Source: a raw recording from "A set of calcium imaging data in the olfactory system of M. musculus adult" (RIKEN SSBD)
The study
In vivo two-photon GCaMP imaging at several stages of the adult mouse olfactory system (sensory neuron cell bodies, their axon terminals in glomeruli, mitral/tufted cells), comparing activity during nasal airflow and during odors at several dilutions.

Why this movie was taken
It is one recording of many in that collection, not chosen for what it shows. The mouse is living and tracheotomized, with artificial sniffing, one cycle per 0.6 s (inferred). GCaMP3 reports calcium in olfactory bulb mitral/tufted cells, inferred to be dendrites in glomeruli; no structures are labelled. Odor: octylamine 1:100 (inferred from the file label) for 12 s. Stimulus times are not recorded; onset at about 55 s is inferred from sampled trials of this series, which would put the end near 67 s. Both panels show the same 274 x 24 µm strip, 0.66 µm per pixel. Top: fluorescence, lightly smoothed. Bottom: dF/F against the mean of 48-53 s, 4 µm blur (black no change, red +30%, yellow +80%, white +150% or more, blue -25%, cyan -50%). 294 frames, 0.095 s apart, each the mean of 3 scans, cover 48.0 to 75.9 s of 81 s. Detector offset, motion and bleaching are not corrected.

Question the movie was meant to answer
Does calcium in these mitral/tufted cell structures change around the odor exposure, and if so where, when and in which direction?

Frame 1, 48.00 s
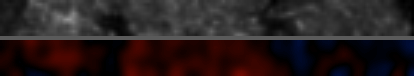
Mitral and tufted cells are the olfactory bulb's output neurons. Each typically sends a primary dendrite into one glomerulus, where axons of sensory neurons sharing one odorant receptor release glutamate onto its tuft. The resulting depolarisation and spikes let calcium in, and GCaMP3 reports it fast enough to follow single sniffs, though it blurs the falls: at body temperature it lets go of calcium with a half-time near 0.13 s [PMC4630588]. Periglomerular and short-axon cells inhibit the tufts and sensory terminals, so an odor can raise calcium in some glomeruli and lower it in others. Artificial sniffing alone can also drive sensory neurons, partly through their mechanical sensitivity. Octylamine, an amine, will test which tufts respond beyond that airflow-driven activity.

The tissue is now in its pre-odor state, about 7 s before the inferred onset. Fine, mottled neuropil forms roughly three stretches, 50-90 µm long, separated by dim gaps; these are probably neighbouring glomeruli, with the gaps perhaps vessels or unlabelled cell bodies, though nothing here identifies them. Calcium signal is modestly above the baseline mean in the stretch with the brightest neuropil and in the middle one, but mixed or slightly below it in the third. Because this frame belongs to the baseline itself, that difference probably reflects ongoing, perhaps sniff-coupled activity; noise, drift or slight motion could also contribute, and one frame cannot separate them.

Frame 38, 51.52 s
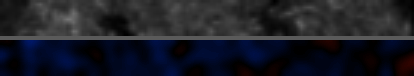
The mitral and tufted cell dendrites are in their resting, airflow-driven state, and two of the three territories follow the sniffs. GCaMP3 signal in the stretch with the brightest neuropil rises and falls about every 0.6 s, by roughly 10 percentage points from trough to peak. The middle stretch does the same at about half that size and in step with it. The far-end stretch shows no clear rhythm. The elevation at 48.00 s was therefore probably one sniff peak, and the slight dip at 51.52 s lies just after a trough deepened by a slow sag.

Sensory neurons and mitral/tufted cells are known to lock to sniffing without odor, partly through mechanical sensitivity [PMC7378796], so airflow probably drives the first two glomeruli together while the far end's receptors respond little. Smaller patches that change place and sign are better explained by photon noise. The late dip is not evidence of inhibition, since these moments help define the baseline, and the neuropil and dim gaps hold their positions. An odor response must exceed this rhythm and persist in the same place.

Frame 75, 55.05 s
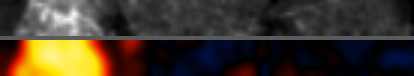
The mitral and tufted cells of one glomerulus have abruptly been driven: calcium signal across the stretch with the brightest neuropil is still at baseline at 54.86 s, about 45% up at 54.95 s and roughly doubled by 55.05 s. The rise therefore takes about 0.2 s, a third of one sniff cycle, far exceeds the resting sniff rhythm and brings out a tangle of fine processes, probably tuft branches. It fits octylamine arriving with a single inhalation near the inferred onset. Sensory axons probably release glutamate together, and coupling between sister tufts may add to the synchrony.

The signal fills about 50 µm and falls off steeply at both margins, strengthening the guess that this stretch is a single glomerulus. The weak rise just beyond them could be out-of-focus light. The other stretches stay within their resting range, so neither excitation nor inhibition is evident there yet. Motion is an unlikely cause, because the neighbouring neuropil keeps its position and brightness. Whether the response persists is still open.

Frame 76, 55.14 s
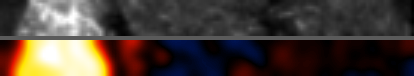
The tufts in the driven glomerulus are still loading calcium: in under 0.1 s the signal climbs from roughly 80-110% above baseline to about 120-150% across most of the stretch. Calcium entry is probably still outpacing its removal, through spikes reaching the tuft and synaptic depolarisation. GCaMP3's slow binding also means that part of this climb may report entry that has already happened.

The responding territory gains amplitude without widening. Its margins stay where they were and the interior rises together, which fits sister tufts sharing one sensory input better than a wave crossing the neuropil. The peak is somewhat uneven, perhaps because some branches are denser or in better focus.

The faint rise in the adjacent dim gap persists and still fits stray light, exaggerated there by a low baseline. The other stretches, including the far end where weak values change sign, remain within resting flicker, so they show neither recruitment nor inhibition.

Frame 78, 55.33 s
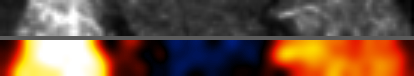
Octylamine's drive now reaches a second set of mitral and tufted cell dendrites. The stretch at the far end, near baseline at 55.14 s, rises by roughly 25-35% in places at 55.24 s and by about 45-80% at 55.33 s. Calcium climbs across some 85 µm almost together, strongest around a thin, curved process beside the dim gap, probably a dendritic branch. This fits shared sensory input to one glomerulus, though two adjoining ones are possible.

These tufts reach a 50% rise almost 0.4 s after the first glomerulus did, more than half a sniff later. Their sensory neurons may bind octylamine more weakly and reach threshold later, or early inhibition may delay the tufts. The middle stretch stays flat to slightly below baseline, so excitation did not sweep through the neuropil between them. That shallow dip is more continuous but still no deeper than the sniff troughs before odor, so it cannot be called inhibition.

In the first glomerulus, calcium passes about 150% above baseline, where the display scale can hide any further climb.

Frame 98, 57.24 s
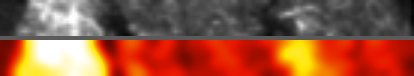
Octylamine's drive now produces three different time courses. The first glomerulus stays strongly excited but pulses with the sniffs: calcium dips to about 125-135% near 55.6, 56.2, 56.8 and 57.3 s and climbs past 150% between. Each inhalation probably renews the sensory input, with calcium partly cleared before the next. The far-end tufts peak at 55.62 s at about 110-150%, then most fall to roughly 25-45% by 56.95 s, with hardly any sniff pulses. Feedback inhibition or adapting sensory input could cause this; a decay lasting over a second is too slow for GCaMP3 unbinding alone. About 25 µm around the curved process stays near 80%, which could mean two adjoining glomeruli or differing tufts within one.

The middle stretch stays slightly below baseline through about 55.9 s, then rises to about 20-30% by 56.57 s and holds. It climbs while the far end falls, which argues against stray light from that side. Weakly tuned sensory input, perhaps released from early inhibition, could explain this delayed recruitment. The preceding dip is no deeper than resting sniff troughs, so it does not establish inhibition.

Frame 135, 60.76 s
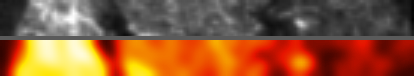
Octylamine's drive is shifting between glomerular territories. Averaged over each sniff, the middle stretch slowly recruits its mitral and tufted cell dendrites, from about 25% above baseline to nearly 50%, and a thin oblique process emerges there. This climb spans several sniffs, too slow for GCaMP3 lag alone. Sensory input or recurrent excitation may be building, or early inhibition waning. The first glomerulus sags meanwhile, so its stray light cannot explain the rise.

That glomerulus falls from a sniff average near 147% to about 113%, while still swinging between roughly 90% and 135% with each 0.6 s cycle. It is still strongly driven by every inhalation, but its sensory neurons are perhaps adapting or its inhibition growing. The middle stretch begins to pulse too, weakly and a little over 0.1 s later.

The far-end tufts fall to roughly 15% by 58.4 s and stay low, with only a weak upturn at the end, so their first response is transient despite continued odor. The curved process fades too, leaving a compact spot some 12-15 µm across at about 60%, perhaps a dendrite crossing the plane. The spot still pulses with the sniffs while its neighbours hardly do, which favors differently driven tufts or cells within one territory.

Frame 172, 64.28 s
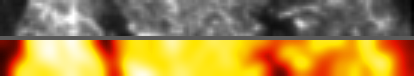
Octylamine's drive re-excites the far-end mitral and tufted cell dendrites while odor is presumably still present. Their sniff-averaged calcium climbs from about 25% above baseline to 45% by 62 s and 75-80% by 64.2 s. The climb goes up in steps, because these tufts now pulse with each sniff, peaking about 0.2 s after the first glomerulus. The far-end response so far thus has an early peak, a trough and a second phase, and the weak upturn near 60.7 s was its start.

The curved process reappears beside the compact spot, and another patch lights near the outer margin, with less active neuropil between. This patchiness fits branches of differently driven cells, though focus or baseline differences could contribute.

The middle stretch also climbs, to a sniff average of about 85% with swings of 70-97%, peaking about 0.1 s after the first glomerulus, which slips to about 107% while still swinging between 90% and 130%. The delay changes abruptly at the dim gaps and is even inside each territory, so three units seem to be driven at different sniff phases; one uniform brightness or focus change would move them together or exactly opposite. Waning inhibition shared by the two weaker territories could explain their parallel rise; so could strengthening sensory input or recurrent excitation.

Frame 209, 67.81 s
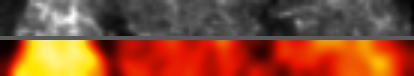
The mitral and tufted cells lose much of their drive close to the inferred odor end, and in the order in which the three territories peak within a sniff. All keep full-sized sniff pulses through about 66.9 s. The sniff-averaged signal then falls halfway to its new low at about 67.0 s in the first glomerulus, 67.1 s in the middle stretch and 67.3 s at the far end. The first fall comes 12 s after the response began, matching the stated odor duration, so octylamine leaving the nose is the likeliest cause, with pumps and exchangers clearing calcium once sensory glutamate wanes.

The middle stretch collapses furthest, from roughly 90% above baseline to 35-40%. Its late build-up therefore probably needed continuing odor input rather than self-sustaining recurrent excitation. The far-end tufts drop from about 87% to near 50%, staying highest at the outer patch.

The first glomerulus drops to 60-80%, gives one small pulse near 67.2 s, then a larger one that reaches about 100% by 67.81 s. Both keep the earlier 0.6 s spacing, so the next sniffs still excite these tufts. Residual odor acting on sensitive receptors, or release from inhibition, could explain the recovery. The gaps dim alongside their neighbours, supporting stray light there.

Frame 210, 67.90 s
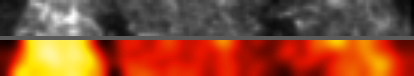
The mitral and tufted cells show no resolvable new change over this 0.1 s, which spans opposite points of the sniff cycle in the three territories. The first glomerulus is at the top of a pulse, at about 100% above baseline, about 1.2 s or two sniff intervals after its last full peak, so its recovery is timed like the earlier sniff responses. Its tufts are probably still excited on each inhalation, by residual odor or by airflow.

The middle stretch stays near 30% and the far-end tufts near 40-45%, highest in the same upper and outer patches. Both are at the bottom of their cycle, since they peaked later than the first glomerulus throughout the odor. A single step here therefore cannot tell a pause in the decay from a sniff trough. The largest local difference lies in the dim gap between these two stretches, where signal rises slightly on a low baseline; photon noise explains that better than dendritic calcium entry.

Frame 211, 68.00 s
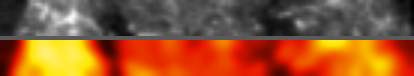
Calcium in the far-end mitral and tufted cell dendrites edges upward again, as a new sniff pulse probably begins there. Signal rises by about 12 percentage points averaged over that stretch, from roughly 42% to 54% above baseline, and the upper and outer patches reach about 70-80%. A rise this broad is hard to blame on photon noise.

The first glomerulus eases from about 100% to 93%, just past its own peak, while the middle stretch turns up slightly, from about 31% to 38%, so brightness did not change uniformly. The order is the one seen on each sniff during odor: the first glomerulus leads, and the others rise as it starts to fall. The inhaled air therefore still excites these tufts. Residual octylamine is one possible drive; airflow is a less likely one at the far end, where no clear sniff rhythm was visible before odor. Only successive sniffs can show whether the decline between pulses has stopped.

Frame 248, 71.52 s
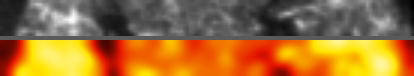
Mitral and tufted cells regain calcium in the two weaker territories, more than 3 s after the inferred odor end. The far-end tufts lead: their sniff average climbs from about 58% above baseline to about 100% by 70.5 s and then holds, with pulses up to 120% and near 150% at the outer patch. That patch now exceeds the first glomerulus, whose average stays near 83-89% while it swings between about 70% and 100%. The middle stretch climbs more gently, from about 36% to 57% by 70.5 s, and pulses between roughly 45% and 70%.

The sniff pulses have shifted in time. The middle stretch now follows the first glomerulus by about 0.23 s instead of 0.1 s, and the far end by about 0.30 s instead of 0.22 s. Weaker sensory input reaching threshold later in each sniff would do this, so octylamine lingering in tubing or mucus at a lower concentration is a good candidate. Altered inhibition could also shift the phase, and rebound after inhibition wanes could add to the climb. Drift is less likely, because the dendrites keep their positions and the first glomerulus stays level.

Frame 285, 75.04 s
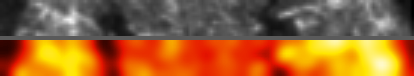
Mitral and tufted cells of the far-end stretch now hold the strongest relative response, while the first glomerulus slowly loses drive. Averaged over each sniff, its calcium slips from about 89% to 69% above baseline, retreating first at the flanks, and the dim margin beside it darkens in step, as stray light would. The middle stretch keeps its gain: it averages 55-59% throughout, pulsing between about 40% and 74%. The far-end tufts average about 100-110%, pulsing between 75% and 135%, with the outer patch at about 150% on the strongest sniffs around 73 s.

The first glomerulus's decline is too slow for GCaMP3 unbinding alone, so its input is probably waning gradually. If lingering octylamine were simply thinning, this early, strongly responding glomerulus should outlast the far end. The reverse suggests that its sensory neurons are adapting, or that the far-end tufts are escaping inhibition. In another study, mitral/tufted responses weakened after 30 s of odor because peripheral input fell, while stimulating the nerve directly still worked [PMC4585128], which makes adaptation plausible. Bleaching might add to the decline, but a uniform loss would not spare the far end.

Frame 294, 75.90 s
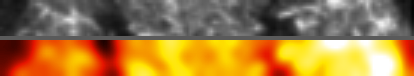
Mitral and tufted cell tufts in the three territories still rise and fall with every sniff, but not together. The middle stretch rises from about 40% to 66-71% above baseline within 0.3 s, falls back by 75.6 s and rises again by 75.90 s; the far-end tufts swing with it, slightly later, between about 77% and 123%. The first glomerulus runs nearly opposite, between about 54% and 78%. It leads the middle stretch by nearly 0.3 s and the far end by about 0.34 s, so its trough meets their peaks.

The spacing of about 0.6 s matches the artificial sniff, so inhaled air probably still delivers a timed input that each glomerulus answers at its own phase, set by receptor sensitivity and inhibition. GCaMP3 unbinding, with a half-time near 0.13 s, is fast enough for these falls. The dendrites show no clear lateral shift. A focus rhythm could mimic near-opposite swings taken alone, but not the intermediate lags of about 0.1 and 0.2 s during the odor. The slower trends survive averaging over each sniff, and calcium remains elevated about 9 s after the inferred odor end.

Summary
Mitral and tufted cells collect glutamate from olfactory sensory axons in glomeruli, shaped by local inhibition; GCaMP3 reports the resulting calcium entry. Under airflow alone (48.00-54.86 s), the probable dendrites in the first glomerulus and the middle stretch pulsed weakly in step every 0.6 s, while the far end showed no clear rhythm. By 55.05 s, near the inferred octylamine onset, the first glomerulus had roughly doubled its signal, passing 150% above baseline by 55.33 s. The far-end tufts followed almost 0.4 s later, peaked at 55.62 s, sagged to about 15% by 58.4 s and climbed again to a sniff average of 75-80% by 64.2 s. The middle stretch stayed flat or slightly low until about 55.9 s, then climbed gradually to about 85%. During odor every territory came to pulse with the sniffs, the middle about 0.1 s and the far end about 0.2 s after the first. At 67.0-67.3 s they fell in that order, but not to baseline. The first glomerulus then slowly declined, while the far-end tufts regained calcium and became the strongest, their pulses now about 0.3 s behind.

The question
Yes, calcium changes, and upward; the answer is clear for where and when, partial for cause. The resting frame at 48.00 s and the driven one at 55.14 s show an abrupt increase confined to one glomerular territory. By 64.28 s all three are elevated, 68.00 s shows a partial fall and 75.90 s shows high calcium with the ranking reversed. The middle stretch's early dip is no deeper than resting sniff troughs, so it does not establish inhibition. The fall comes 12 s after the rise, as a 12 s odor would produce. Three repeat trials of the same field show the same sequence, with onsets differing by up to 0.4 s and the fall again 12 s later, so drift or chance is unlikely. Stimulus times are still inferred and no odor-free trial was compared, so octylamine as the cause is strongly suggested rather than proven.

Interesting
1. The territories exchange rank: the first glomerulus leads at 55.14 s, the far end at 75.90 s. Sensory adaptation in one and escape from inhibition in the other could do this. The reversal is secure and recurs in the repeats; its cause is not known. Imaging sensory terminals and tufts together, then blocking GABA receptors, would separate them.

2. Calcium stays high about 9 s after the inferred odor end, and the far-end tufts climb again after 68.00 s. Because the fall tracks the onset by 12 s, a much later true offset is unlikely; lingering octylamine or persistent network activity could explain it. Recording odor concentration with a photoionization detector, varying pulse length and using a faster-clearing odor would test this.

3. Each glomerulus answers the sniff at its own phase. The first two pulse together in plain air, separate by about 0.1 s during odor and by 0.23-0.28 s afterward, while the far end goes from about 0.2 s to 0.30-0.35 s behind the first. The phase is even within a territory and steps at the gaps. Receptor-dependent latency that lengthens as odor thins, or inhibition between glomeruli, could cause it. The phase shifts are clear, the mechanism is a guess; a single focus movement could not produce the intermediate lags. Logging sniff phase, changing the sniff rate and repeating at several dilutions would test it.

